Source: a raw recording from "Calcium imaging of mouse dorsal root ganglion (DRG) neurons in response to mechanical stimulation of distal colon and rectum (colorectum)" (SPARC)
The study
The authors keep DRGs (T12 to S1) connected to the colorectum ex vivo in warm Krebs solution, apply mechanical and chemical stimuli to the gut, and record which sensory neurons respond and in which ganglia.

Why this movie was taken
It is one of many recordings in the collection, not selected for what it shows, and may be uneventful. It is the T12 ganglion of mouse 20200907 (saline group; sex and age not given). The file name indicates graded colorectal distension (15 to 60 mmHg); onset times are not recorded. VGLUT2 neurons express GCaMP6f (brighter when calcium rises); widefield. Only a small share of a ganglion's neurons serve the colon. Left: fluorescence, reduced in size. Right: same field, aligned, each spot's rise over its baseline relative to its surroundings (black none, white 5%), lightly smoothed; it hides field-wide changes, and focus shifts, movement or debris can light it up. Rings or crescents appearing with tissue shifts are probably dust. One frame in 7 of 1225 was kept (175), so brief events can be missed. No time stamps (complete recordings of this series last about 30 to 35 s); scale unknown.

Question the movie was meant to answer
Do any neurons in this ganglion change their calcium signal during colorectal distension, and if so where and when?

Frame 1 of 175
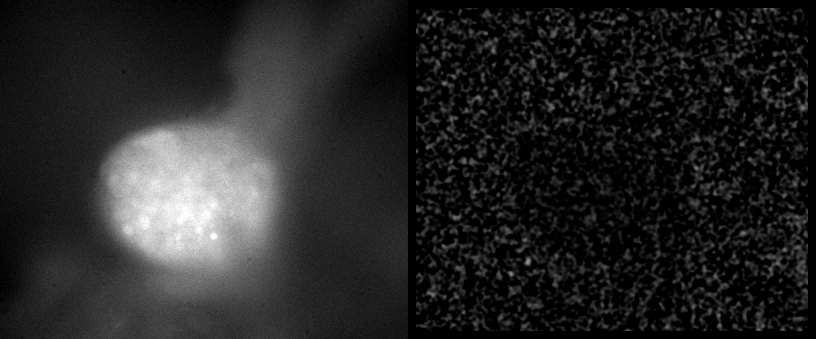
The T12 dorsal root ganglion holds the cell bodies of sensory neurons, packed into a rounded mass, with a dimmer nerve or root trunk leaving from one side. Each neuron sends one branch to peripheral tissue and another to the spinal cord. A small minority innervate the colorectum, and T12 probably contributes through the splanchnic pathway. In colonic afferents generally, stretch of the gut wall opens mechanically gated channels in the endings, and spikes travel toward the cord. Spikes that also invade the soma open voltage-gated calcium channels there; GCaMP6f binds the entering calcium and brightens within a fraction of a second, then fades as calcium is pumped out. Distension therefore tests which VGLUT2 neurons fire, and graded pressure could separate low- from high-threshold fibres.

At present the ganglion appears to be at rest. Many somata blur together in a bright mass, with a few compact bright cells near the margin away from the trunk. Their brightness may reflect high GCaMP expression, raised resting calcium or sharper focus, so it is not evidence of firing. The rise map shows only fine speckle, weaker over the ganglion than around it, as expected of noise where signal is strong. No soma-sized rise stands out.

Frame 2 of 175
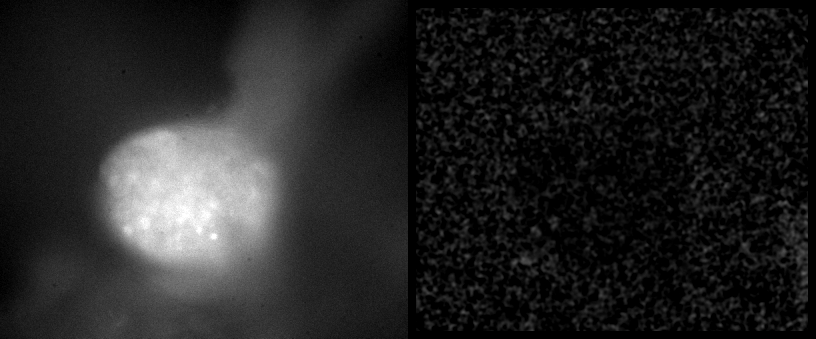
The VGLUT2 neurons still appear to be at rest, with no soma-sized calcium rise standing out inside the ganglion. The compact bright somata near the margin away from the trunk keep their places and show no matching rise, so their brightness still reads as steady GCaMP6f signal rather than new firing. This step probably covers only about a fifth of a second, long enough for a vigorous burst to begin brightening a soma, but too short to say whether distension has begun or whether colonic afferents are present here.

The speckle over the field is fainter than before. A weak patch persists just outside the ganglion edge, on the side opposite the trunk, and a diffuse haze lies well outside the ganglion. Neither coincides with a resolved cell body, so slight tissue movement or uneven background is likelier than neuronal calcium entry.

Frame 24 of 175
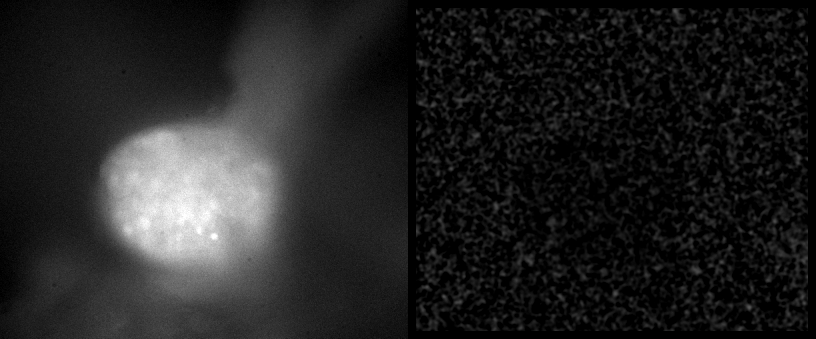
The VGLUT2 neurons remain quiet over this stretch, probably about four seconds. No soma inside the ganglion shows a calcium rise that builds and persists, and the compact bright cells near the margin keep their places and pattern without a matching rise. A sustained discharge would load the soma with calcium spike after spike and hold GCaMP6f bright across successive frames, so such firing is unlikely in the neurons that can be resolved. A few isolated spikes, or activity in deep, blurred cells, could still be missed.

The whole ganglion looks slightly dimmer than before, more likely from indicator bleaching or a small focus change than from calcium falling in every neuron at once. The patch beside the ganglion and the distant haze have largely faded, which supports the earlier non-neuronal reading. The colon may not yet be distended, or the visible neurons may not supply it; this silence cannot separate the two.

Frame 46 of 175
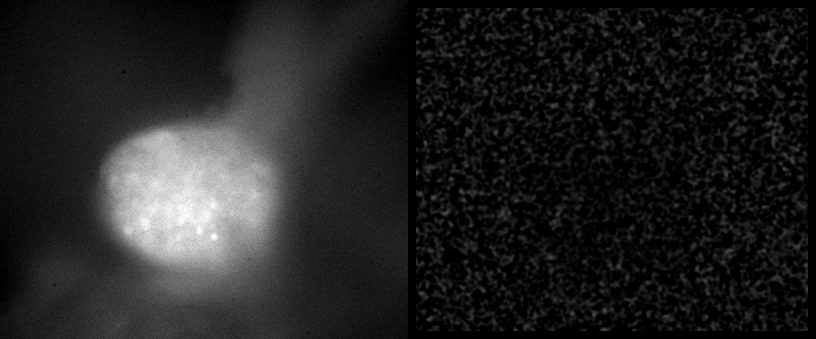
The VGLUT2 neurons stay quiet for probably another four seconds. No resolved soma develops a calcium rise that holds from one frame to the next, and the compact bright cells near the margin keep the same pattern. The rise map shows only changing speckle, still weakest over the ganglion, and the liveliest part lies largely outside the cell-body mass, so it does not point to neuronal calcium entry.

The silence now covers roughly the first quarter of the recording, which also argues against strong ongoing discharge in the resolved cells. It says less about distension, because T12 is reached by splanchnic afferents. In mice, low-threshold muscular afferents are scarce in that pathway, about 10% of its mechanosensitive fibres, and adapt faster than pelvic ones, while high-threshold mesenteric endings make up about half (PMC6288476). Low pressure might therefore recruit few cells here. Either distension has not started, the pressure is still below threshold, or the colonic neurons here are few, deep or firing too sparsely to detect.

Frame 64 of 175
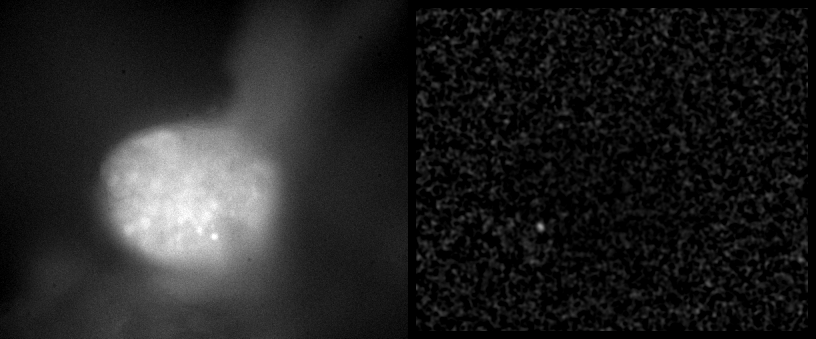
One VGLUT2 neuron near the ganglion margin, on the side away from the trunk, has probably just fired. A compact, soma-sized calcium rise appears there in the rise map, the first in this recording to stand clearly above the speckle. It lies among the compact bright somata and was absent about half a second earlier, so its onset is abrupt. Such a step fits a short burst of spikes invading the soma and opening voltage-gated calcium channels. The increase is only a few percent, too small to see in the raw fluorescence, and may be diluted by out-of-focus light from neighbouring cells.

The other somata stay quiet and no shift-like rim appears around them, which argues against whole-ganglion movement. The neuron could be a colonic stretch afferent recruited by distension, but spontaneous firing is equally possible without the pressure timing. One frame cannot yet show a sustained discharge; persistence or a smooth decay would strengthen the neuronal reading.

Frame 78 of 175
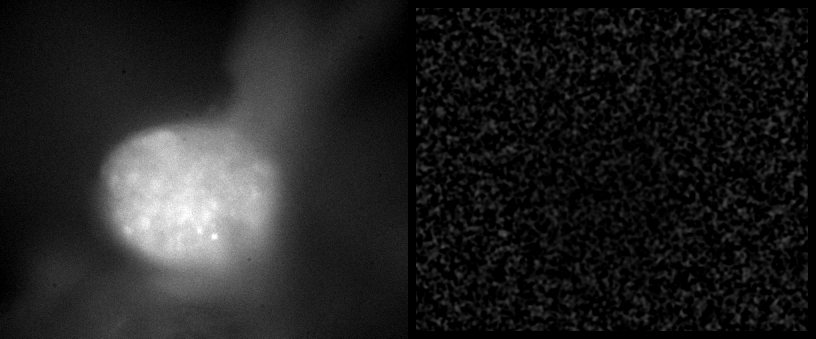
The marginal VGLUT2 neuron's calcium rise was brief, as expected if it fired one or a few spikes rather than a sustained train. At the same place inside the ganglion edge, about half the rise is left 0.4 s after the peak and it is lost in the speckle by about 1 s. This staged fade strengthens the neuronal reading: once firing stops, the soma probably buffers and pumps out its small calcium load, and GCaMP6f dims as calcium unbinds. In an earlier study of VGLUT2 neurons with GCaMP6f, single spikes usually gave rises above 3% that were gone within 1 to 2 s (PMC6513768), so even one spike could account for this event. A single noisy frame is now unlikely, though a small local movement is not excluded.

The neuron does not visibly fire again over the next two seconds or so, and no other soma joins it. One brief event suits a stray spontaneous spike, a rapidly adapting response to a pressure change, or a colonic afferent near threshold, which in that study's experience gives only a few spikes over seconds. These cannot be separated without the onset time.

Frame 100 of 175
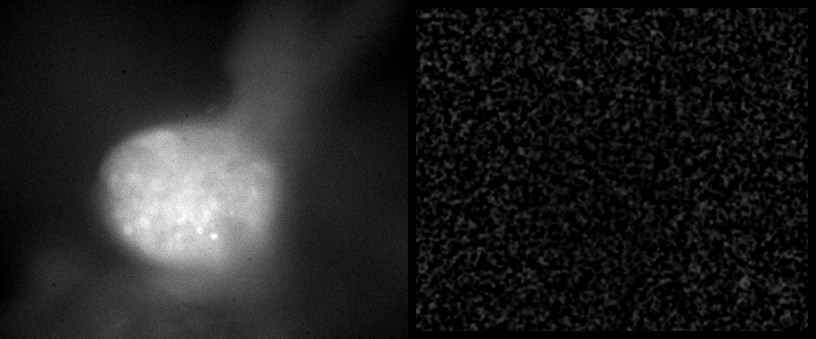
The marginal VGLUT2 neuron probably fires again, weakly, part-way through this otherwise quiet stretch of about four seconds. A faint rise of 1 to 2% returns at the same soma-sized spot five to six seconds after the first event, lasts about half a second (around frame 95) and is gone before the last frame. The ganglion lies still as it appears, and a larger sideways slip afterwards leaves no spot there, so movement is not a ready explanation. A rise this small could come from a single spike, diluted by out-of-focus light from neighbouring cells.

Recurrence at one place makes random noise less likely than after the first event, but two brief events so far apart do not amount to a discharge that tracks gut-wall tension. Slow spontaneous firing fits at least as well as sparse recruitment by pressure.

No other soma joins in, and the compact bright cells keep their pattern without a matching rise. The faint ring-like spot now visible lies well outside the cell-body mass, so it is more likely dust revealed by a slight tissue shift than calcium entry. More than half the recording has passed without sustained firing in any resolved neuron, though sparse or deep responders could still be missed.

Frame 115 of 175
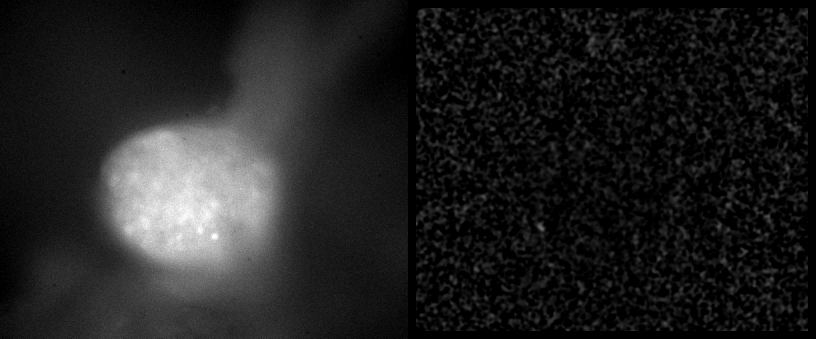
The marginal VGLUT2 neuron has probably just fired again, and more often than before. A compact, soma-sized rise of 2 to 3% now stands above the speckle at the spot of the earlier transients, having climbed over about 0.4 s, as expected if one or a few spikes suddenly let calcium into the soma. A weaker rise came there about a second and a half earlier (frame 106) and faded over roughly a second. That earlier one began as the ganglion slipped slightly, so it is less certain; the present one began with the tissue still.

Return to the same spot makes one neuron likelier than several neighbours, and the tissue being still argues against a shift at the edge of a bright cell. If both rises are real, the neuron fires once every one to two seconds here. That is faster than pressure steps of 5 s, which an earlier colorectal study of this kind used (PMC6513768), so each event need not mark a new step. Slow irregular firing, spontaneous or driven by a held pressure near threshold, fits better. No other soma joins in.

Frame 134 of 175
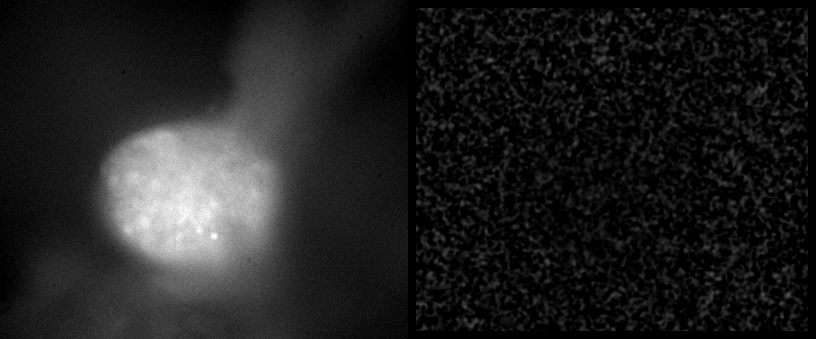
The marginal VGLUT2 neuron has probably fired in brief, separate events rather than a sustained train. The rise seen at the last note fades within about a second, then another, somewhat stronger at about 3%, appears at the same place some two seconds after it (frame 124). This one reaches its peak within about 0.4 s and falls away in steps over the next half second or so, the quick rise and slower decay expected of calcium entering with one or a few spikes and then being cleared.

Random noise would rarely return to one soma-sized spot. Movement is also a weaker explanation now, because the tissue was still during this event, and when the ganglion slipped about a second later the spot did not light. With gaps of about two seconds and no build-up, this looks like slow, irregular firing rather than tonic coding of held pressure. Gut-wall contraction is a possible drive, but earlier work with this kind of preparation bathed it in nifedipine, which suppresses contraction (PMC6513768); whether that was done here is unknown.

No other soma joins in, and the weak patches beside the trunk lie outside the cell-body mass, so they are probably background or dust. By the end of this interval the resolved neurons are quiet again.

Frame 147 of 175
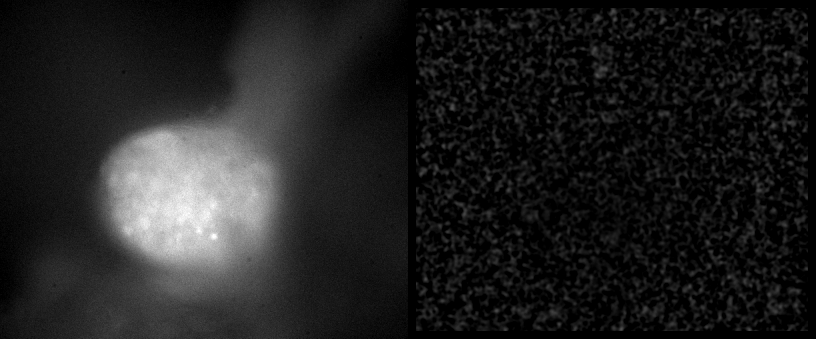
A second VGLUT2 neuron may be starting to load with calcium, while the marginal neuron that fired in brief events falls silent. Just inside the ganglion margin, on the trunk-ward half and well away from the earlier cell, a very faint soma-sized rise of about 1% appears around frame 143 and is still there, unchanged in size, at the end of this interval about a second later. It is barely visible against the speckle in any one frame, but averaged over that second it exceeds the change at other places in the ganglion. A low rate of spiking could hold the indicator slightly up in this way; so could a small focus change at the edge, and a rise this small cannot settle it.

The first neuron's last calcium load has presumably been buffered and pumped out, and no other soma brightens. A weak patch beside the trunk comes and goes without growing. It lies in dim background where there is no resolved soma, so slight movement of the trunk or dust is likelier than neuronal calcium entry. Sparse spikes or deep, blurred responders could still be missed.

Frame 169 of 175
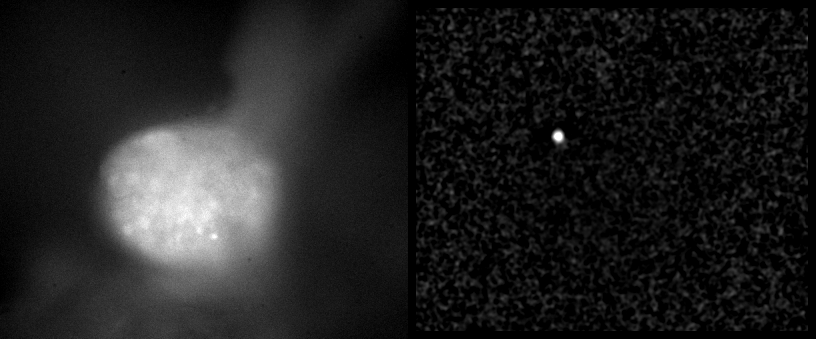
The second VGLUT2 neuron now fires strongly and repeatedly, giving the largest and longest calcium rise so far. It lies just inside the ganglion margin on the trunk-ward half, away from the compact bright somata where the earlier transients arose, so it is a different cell. Its faint early rise strengthens about half a second into the interval and reaches roughly 6% about half a second to a second after that, drops by more than half over about a second, then climbs past the first peak to about 10%. GCaMP6f would only fade after a single burst, so the second climb implies renewed calcium entry, probably from a faster or longer volley of spikes.

The signal stays compact and fixed for over three seconds while the ganglion holds still, which argues against dust or tissue shift. The two phases could be a splanchnic afferent that adapts and is then recruited harder as pressure steps up; a late response would also suit a high-threshold mesenteric or serosal ending. Spontaneous discharge, or input from another tissue, remains possible without pressure timing.

The first marginal neuron also fires once more, briefly and by 2 to 3%, during the second climb (frame 166). Its transient fades within half a second while the other cell keeps climbing, so the two are not firing in step. No third soma convincingly joins in.

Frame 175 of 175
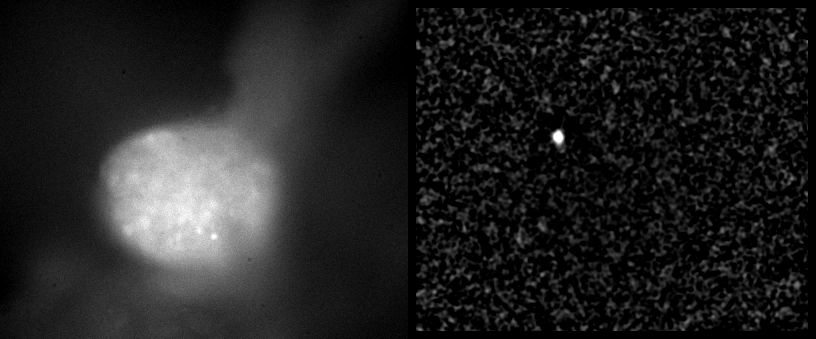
The second VGLUT2 neuron climbs a little further and then holds its calcium high until the recording stops, so it is probably still firing. Measured against its surroundings in the unprocessed fluorescence, the rise goes from about 10% to about 13% in the first half second and then stays level to the end, without the fade seen after its first phase. Continued spiking would explain a level plateau by replacing calcium as fast as it is pumped out, though less than a second of plateau is seen. The signal stays fixed and compact, which continues to favour one soma over tissue shift.

The first marginal neuron probably fires once more in the last two frames, with a rise of about 2% at its usual spot, about a second and a half after its previous event. The recording ends before it can fade, and the map's final frames are noisier, so this is less certain. The ganglion therefore shows one strong, late, sustained response and one neuron giving small, brief, repeated transients. A sustained discharge suits an afferent held above threshold by stretch, but without pressure times or the recovery phase, a link to distension remains a guess.

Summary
The T12 ganglion houses sensory neurons whose spikes, started in peripheral endings, can invade the soma and let calcium in; GCaMP6f then brightens and fades as calcium is cleared. Taking 30 to 35 s for the whole recording, the resolved VGLUT2 neurons were quiet for roughly the first 11 to 13 s. One soma-sized spot near the margin, away from the trunk, then rose by about 4% (frame 64) and was lost within about a second. Smaller brief rises returned at the same spot around frames 95, 106, 114, 124 and 166, and probably again at the very end, as expected of one neuron firing one or a few spikes at a time. Those at 95 and 106 are the least certain.

A different neuron, just inside the margin on the trunk-ward half, began a very faint rise around frame 143 (24 to 28 s). It strengthened from frame 150, reached about 6% near frame 155, fell by more than half over about a second, then climbed to about 13% by frame 171 and stayed there to the end. Renewed spiking probably drove the second climb. No third soma convincingly joined in, and recovery was not recorded.

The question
Yes: two neurons change their calcium signal, one strongly and one weakly. The strong one lies inside the margin on the trunk-ward half, starts faintly around frame 143, is clear from about frame 151 and is at its strongest from frame 169 to 175. Its compact, fixed, several-second rise is hard to explain by dust or movement. The weaker one, near the margin away from the trunk, shows brief rises of about 1 to 4% that recur at one spot at frames 64, 95, 106, 114, 124, 166 and 174 to 175. Most came while the tissue was still, and most slips of the ganglion did not light the spot, so real spikes are the likelier reading; only the rise at 106 began with a slip. Frames 1, 46, 78, 100 and 134 show no response. Whether distension caused either signal cannot be settled, because pressure times and recovery are missing. Deep or sparsely firing neurons could also have been missed.

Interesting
1. The late responder rose, sagged and rose again. This could mean adaptation followed by recruitment at a higher pressure, or two spontaneous volleys. An earlier study with this kind of preparation used 5 s steps of 15, 30, 45 and 60 mmHg (PMC6513768), and high-threshold mesenteric endings are about half of the mechanosensitive splanchnic afferents (PMC6288476), so a cell recruited only by the higher steps is plausible. I am sure of the two phases, unsure of the cause. Synchronised pressure, repeated steps and a longer recording would test it.

2. The weaker source gave small, brief, irregular rises over the last two thirds of the recording, some only one to two seconds apart. In that earlier study a single spike usually raised GCaMP6f by more than 3% and the signal recovered within 1 to 2 s (PMC6513768), so each event may be one or a few spikes. It could be a spontaneously active cell, or an afferent near its threshold. Gut contractions are a weaker candidate if nifedipine was in the bath, as it was in that study. Confidence that it is one neuron is moderate, and in the cause low. Full-rate traces and a no-distension control would help.

3. The strong responder fired without visible recruitment of its neighbours; the only other active cell lay well away along the margin and did not follow its time course. This suggests little cross-excitation between somata in this saline-group ganglion, whereas coupling through satellite glia increases after colonic inflammation (PMC4602093). Confidence is low, since small rises could hide in widefield blur. Confocal imaging with and without gap-junction blockers, comparing saline and inflamed mice, would test it.

